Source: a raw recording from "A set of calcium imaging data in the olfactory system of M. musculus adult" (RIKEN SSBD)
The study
The authors use in vivo two-photon GCaMP imaging in adult mice to compare activity during nasal airflow and during odors at several dilutions, in sensory neuron cell bodies, their axon terminals in glomeruli, and mitral/tufted cells.

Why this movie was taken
It is one trial of a series in a tracheotomized mouse with artificial sniffing (one cycle per 0.6 s, inferred). GCaMP3 (brighter when calcium rises) is imaged in olfactory bulb mitral/tufted cells, probably dendrites in glomeruli (inferred). Odor: benzaldehyde 1:100 (inferred from the label), for 12 s. Stimulus times are not recorded; onset near 55 s is an estimate from other sampled trials. Both panels show the same 493 x 24 µm strip. Top: fluorescence, gray. Bottom: dF/F against the 48-53 s mean, blurred 4 µm: black no change, red +30%, yellow +80%, white +150% or more, blue -25%, cyan -50%. Frames are 0.105 s apart, each the mean of 3 scans, from 48.0 to 75.8 s of an 81 s recording. No motion or bleaching correction; detector offset not subtracted.

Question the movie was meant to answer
Does mitral/tufted calcium signal change around the odor period or with the sniff cycle, and if so where, when and in which direction?

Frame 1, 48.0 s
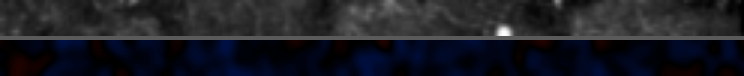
Mitral and tufted cells, the output neurons of the olfactory bulb, are at rest here, in the stretch before the estimated odor onset. Each normally sends one apical dendrite into a single glomerulus, where its tuft receives glutamate from the axons of sensory neurons sharing one odorant receptor, while periglomerular and short-axon cells supply inhibition. The broad patches of finely textured GCaMP3 fluorescence, parted by darker gaps, are probably several such tufts in neighboring glomeruli. The compact, very bright body about 10 µm across, at the strip's edge, could be a tufted-cell soma or a cell overfilled with indicator; brightness alone does not mean it is active.

With the trachea bypassed, the experimenter sets nasal airflow. Known work shows that airflow alone can drive sensory neurons mechanically, so these cells may follow each 0.6 s sniff even without odor. Benzaldehyde will test whether receptor input raises calcium in some glomeruli while lateral inhibition lowers it in others, though GCaMP3's slow decay will blunt sniff-locked changes.

For now dF/F sits near or slightly below baseline across most of the strip, with small, weak positive spots that respect no glomerular outline. That resembles noise, or perhaps a low phase of the sniff, which one frame cannot distinguish.

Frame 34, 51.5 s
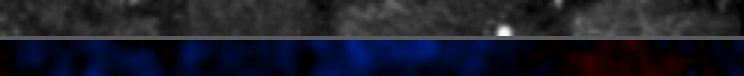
Before the estimated odor onset, the mitral/tufted tufts are already following the artificial sniff. In the central territory GCaMP3 swings by about ±4% once every 0.60 s, and the compact patch and the tufts between it and the center swing by about ±2%, nearly in step. The broad territory beyond the bright body also cycles at about 0.60 s, but weakly (±1-2%) and roughly half a cycle later, so it is above baseline when the center is below, as at 51.5 s. The dark gaps between territories hardly cycle at all.

Airflow alone therefore probably drives these cells, as in other work where, without odor, sensory axon terminals and mitral/tufted cells lock to the sniff (PMC7378796). Territories of opposite phase could receive receptor input at different moments of the sniff, or the broad territory could be inhibited while the center fires; this movie cannot separate the two. Sideways tissue movement is an unlikely cause, because the bright body moves by only a few hundredths of a micrometer at the sniff rate. Local spots reach 10-15%, a background any odor response must exceed.

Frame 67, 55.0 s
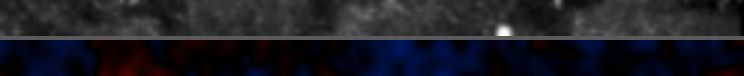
The mitral/tufted tufts keep following the sniff, and no odor response has started. The central territory rises and falls by about ±4% every 0.60 s, with the broad territory weaker and about half a cycle behind, so the apparent exchange of sign between them is their standing difference in sniff phase, not a new event. The weak central rise at 54.3 s is one such sniff peak.

The compact patch also cycles, by about ±2.5% but less evenly. It averages about 8% above baseline at 54.2-54.3 s, with local spots at 15-20%, and is only about 3% above at 55.0 s. It reached similar heights earlier in the recording, so this looks like ordinary airflow-driven or spontaneous input from its receptor neurons, not the start of an odor response. The steady rhythm shows that artificial sniffing is already running, so whatever follows needs more than the arrival of airflow. It also suggests that these glomeruli receive weak, rhythmic drive at rest, which periglomerular inhibition may help shape.

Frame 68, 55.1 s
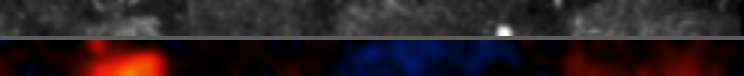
The tufts in the compact patch, weakly raised at 55.0 s, now fire a strong calcium transient. Within one 0.1 s step their GCaMP3 signal climbs to roughly 50% above baseline, far beyond the earlier 10-20% fluctuations, and the raw fluorescence brightens in the same place. The active zone is about 45 µm wide and runs off the strip's edge, so it is probably part of one glomerulus.

So steep a rise suggests a synchronous burst, with receptor axons releasing glutamate and coupled mitral/tufted dendrites depolarizing together. It fits the first odor-laden sniff, close to the estimated onset, though a strong airflow-driven or spontaneous burst is not excluded until it persists or repeats.

The territory beyond the bright body turns weakly positive too, but within its earlier range. The central tufts stay below baseline, as they were before, so their dip is not evidence of odor-evoked inhibition. The bright body stays in place, making tissue movement an unlikely cause of the large rise.

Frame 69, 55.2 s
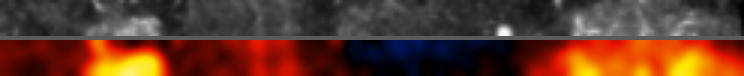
The burst has recruited a second group of mitral/tufted tufts, so at least two glomerular territories are now strongly active. In the compact patch GCaMP3 climbs from about 50% to 80-100% above baseline. The territory beyond the bright body, only weakly positive 0.1 s ago, jumps to roughly 40-80%, with two hot spots that could be separate glomeruli or parts of one. Its weak rise at 55.1 s, which I placed within its earlier range, was probably the foot of this response.

The patch leads by about one frame. In other work, glomeruli with stronger receptor drive fire earlier in a sniff, which could explain the lag. Spread from patch to far territory is less likely, because the central tufts between them stay slightly below baseline, less so than before; they show no new suppression. Tufts between the patch and center rise weakly, perhaps partly from out-of-focus light.

Such a large, selective response fits odor arrival, but one sniff cannot exclude an airflow-driven burst.

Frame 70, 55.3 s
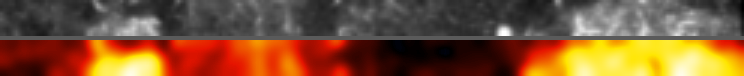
A third group of mitral/tufted tufts, between the compact patch and the center, has now joined the response. Their GCaMP3 signal climbs from about 15-25% to roughly 30-55% above baseline, and the raw fluorescence brightens with it. The rise peaks well away from the patch, with weaker signal in between, so I now doubt that out-of-focus light from the patch explains much of it; these tufts probably receive receptor input of their own, weaker or later.

The territory beyond the bright body climbs to about 80-120% across most of its width, so its two hot spots merge into one broad active zone. The compact patch, first to fire, is still rising, from a mean of about 75% to 100%, though by less than in the step before, so its calcium entry is continuing but no longer accelerating.

The central tufts return only to about 5% above baseline, within their resting sniff swing. Recruitment therefore remains selective, with no sign of lateral suppression so far, and graded onsets fit glomeruli with different input strengths.

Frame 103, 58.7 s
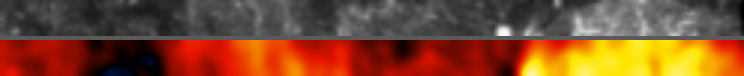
The mitral/tufted response persists across several sniffs, which makes odor drive much more likely than one spontaneous burst, but its glomerular territories now part ways. The compact patch peaks at about 120% above baseline near 55.6 s, is half gone by 57.1 s and is close to baseline by 58.1-58.7 s. The broad territory peaks near 160% in each of the first two sniffs, then settles into a deep sniff rhythm, swinging between about 50% and 95% by 58-58.7 s. The strongest part of the third group swings between about 45% and 75% on the same 0.6 s cycle, about 0.25 s ahead of the broad territory. Inhalation therefore keeps driving these glomeruli.

The patch's fall suggests calcium entry nearly stopped, while its neighbors stay active and the bright body shifts by less than 1 µm. Fading receptor input is a good candidate: in other work, strongly driven glomeruli can receive rapidly adapting glutamate input at higher odor concentrations (PMC8059884). Local inhibition and depolarization block remain possible.

The central tufts do join in. They rise about 0.25 s after the patch, average about 20% by 56-57 s and cycle with the sniff near 25% now, which argues against lateral suppression there.

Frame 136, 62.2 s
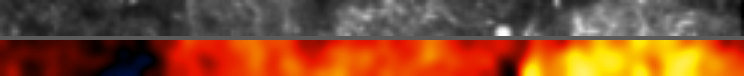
The central mitral/tufted tufts are climbing slowly while the odor continues. Averaged over sniffs, their GCaMP3 signal goes from about 25% above baseline at 58-59 s to about 35-37% by 62 s, extending a rise that began in the first odor sniff, and it keeps a sniff rhythm of about ±6%. A climb over about six sniffs is too slow for GCaMP3 kinetics alone. In other work, weakly driven glomeruli can receive glutamate input that grows over successive inhalations (PMC8059884); odor building up in the mucus or relaxing inhibition could do the same here.

Odor drive is plainly paced by the sniff. The broad territory swings between about 40% and 85% every 0.6 s, its average easing from about 75% to 60%, and the strongest part of the third group eases from about 60% to 50%, cycling by about ±12%. The far-end tufts keep a steady average near 18%. The bright body itself stays only about 7% up, so a general brightening is unlikely.

The compact patch does not recover. It averages within a few percent of baseline, and its sniff swing has shrunk from about ±2.5% before odor to about ±1%, so its tufts have largely stopped following airflow.

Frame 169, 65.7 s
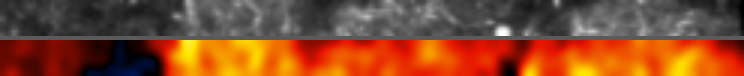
The mitral/tufted response has reached a steady, sniff-paced state, so odor drive probably continues unchanged. The broad territory swings between about 40% and 85% above baseline on every sniff, with its average holding near 60-65%. The third group and the center cycle too, but reach their peaks about 0.25 s and 0.15 s before the broad territory, so at any instant one can look strong while another looks weak without any transfer of activity between them. The central tufts plateau near 35%, and the far-end tufts hold near 16%.

One sniff does stand out. At 65.6 s the part of the third group nearest the compact patch reaches about 60%, against its usual peak of 40-45%, and its fine processes brighten. A single larger burst could reflect a stronger volley of receptor input or a brief lapse of inhibition; it says nothing yet about a lasting gain.

The small spot beside the bright body keeps weakening, from about 55% to 40%, which fits slow adaptation. The compact patch sinks to about 3-5% below baseline. It does so gradually, on a slope already faintly present before odor, so bleaching or slow focal drift is at least as likely as inhibition.

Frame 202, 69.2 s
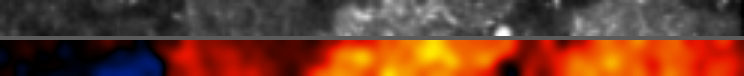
The mitral/tufted ensemble reorganizes just after 67 s, about 12 s after the first response, so the trigger is almost certainly odor offset; repeat trials show the same change, arriving later when the response began later. The broad territory gives a last large sniff response, about 90% at 67.1 s. Its sniff swing then shrinks from about ±20% to ±8%, while its average slips from about 60% to 42%. The third group's strongest part drops from about 40% to under 20%, its edge toward the center settles near 15%, and the far-end tufts reach baseline within about a second. Losing odor-driven receptor input would let calcium clear this fast.

The central tufts do the opposite, rising from about 32% to nearly 60% by 68.2 s and holding there. Their sniff rhythm almost vanishes, as does the third group's, so this calcium is not simply lingering odor sampled by each inhalation. In other work, mitral/tufted glomeruli that fire after odor differ from those firing during it, and release of odor-evoked inhibition is the proposed cause (PMC13066794). That, or rebound firing, would fit. The bright body does not jump at this moment, so a focal shift is unlikely.

The compact patch, about 7% below baseline, shows no step at offset.

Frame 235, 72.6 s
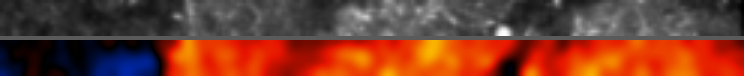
The third group of mitral/tufted tufts becomes active again about 3 s after its off-response. Averaged over sniffs, the part nearest the compact patch climbs from about 27% to 45% above baseline between 69.7 and 71.5 s, and the part that was strongest during odor from about 18% to 30%. Its edge toward the center recovers only from about 14% to 23%. So its drop at 67 s was not a final return to rest. Unlike its odor response, this activity does not follow the 0.6 s sniff but wanders irregularly, which fits drive from within the bulb, such as inhibition slowly lifting, better than fresh receptor input from each inhalation.

The central tufts, near 60% at 69.2-69.7 s, ease to about 47%, still with almost no sniff rhythm. Such slow decline outlasts GCaMP3's own decay, implying continued firing. The broad territory behaves differently: its average slips to about 36%, yet it still swings with the sniff, so airflow or residual odor keeps driving it.

The small spot beside the bright body recovers to about 32%. The compact patch drifts to about 10% below baseline, a slow change in which bleaching or focal drift could account for much of the loss.

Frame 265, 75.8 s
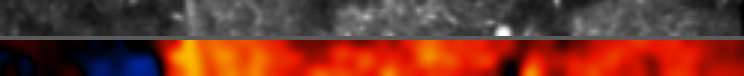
The mitral/tufted tufts remain active about 8 s after the presumed odor end, and the territories still differ in what drives them. The broad territory is not losing calcium: its average stays near 36-40% above baseline, while its sniff swing deepens, from about 25-50% near 73.5 s to 30-55% by 75.5 s. Its tufts are again strongly paced by airflow, more so than before odor, as if residual odor or raised excitability amplifies each inhalation.

The central tufts keep easing, from about 45% to 37%, with little sniff rhythm, so their afterdischarge is winding down slowly. The third group holds near 45% beside the compact patch, brightest along that edge, and the part that was strongest during odor edges up from about 29% to 35%. Its fluctuations remain irregular. The spot beside the bright body stays near 33%. These separate courses argue against one shared loss of drive or general bleaching; local inhibition that relaxes at different rates in different glomeruli is a plausible cause, but it is not imaged here.

The compact patch stays about 10% below baseline without further clear change. At the last frame, about 20 s after onset, most of the ensemble has not returned to rest, though the far-end tufts have.

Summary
Mitral and tufted cells collect receptor-neuron input in glomeruli and send it to the cortex, while local interneurons shape their firing. Before odor their tufts already followed the 0.6 s sniff, by about ±4% in the center and ±1-2% in the broad territory, half a cycle apart. At 55.1 s a compact patch fired; by 55.3 s the broad territory beyond the bright body and a third group beside the patch had joined, and the central tufts followed within the same sniff. The patch reached about 120%, collapsed by about 58.5 s and then drifted to about 10% below baseline. The broad territory peaked near 160%, then swung between about 40% and 85% with every sniff until 67 s. The central tufts climbed slowly to about 35% by 62 s. Just after 67 s, about 12 s after onset and so almost certainly at odor offset, the third group fell, the far-end tufts returned to baseline, and the central tufts rose to nearly 60% while losing their sniff rhythm. The third group recovered from about 70 s. At 75.8 s much of the ensemble was still active. Receptor drive, adaptation and inhibition could together produce these courses, but only mitral/tufted calcium was imaged.

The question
Yes. Mitral/tufted calcium changes with both odor and sniff. The strip is near baseline at 48.0 s, the patch rises at 55.1 s, and most territories are raised at 58.7 s. The odor response is upward, and three repeat trials show the same sequence, with the change at about 67 s coming later when the onset is later. Sniffing was already running before the response, so airflow alone does not explain it, although a no-odor trial and recorded valve times are missing. Sniff locking is clear when every frame is used: 0.60 s before odor in most territories, and much larger during odor (about ±20% in the broad territory, ±11% in the strongest part of the third group, ±6% in the center). Peaks differ in phase, the third group and center leading the broad territory by about 0.25 and 0.15 s. After offset the broad territory still locks; the center and third group almost stop. The central dip at 55.1 s falls within its resting sniff rhythm, so it is not odor-evoked inhibition. The only lasting decrease, in the patch, is small and gradual, and may be bleaching or drift.

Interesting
1. The compact patch fires first, then goes quiet while its neighbors stay active, and its sniff-following shrinks too. I am confident of the collapse, which repeats in all four trials. Adapting receptor input is a good candidate, since strongly driven glomeruli can receive adapting glutamate input (PMC8059884); inhibition or depolarization block remain possible. I have low confidence in suppression below baseline, because the decline is slow, has no step at offset and was faintly under way before odor. Glutamate imaging, a concentration series and GABA-receptor block would separate these.

2. The central tufts swap a sniff-paced response during odor for a larger, nearly unpaced one after it, in every trial. Other work links such off-responses to release of odor-evoked inhibition (PMC13066794). The switch is clear; its cause is a guess. Varying odor duration while silencing local interneurons would test it.

3. Activity outlasts the presumed odor by about 8 s, but only the broad territory and the spot beside the bright body still follow the sniff clearly. Residual odor or airflow may drive those, while the center and third group may run on circuit activity. Stopping nasal airflow after offset should silence the first pair and spare the second; a photoionization detector would measure leftover odor.

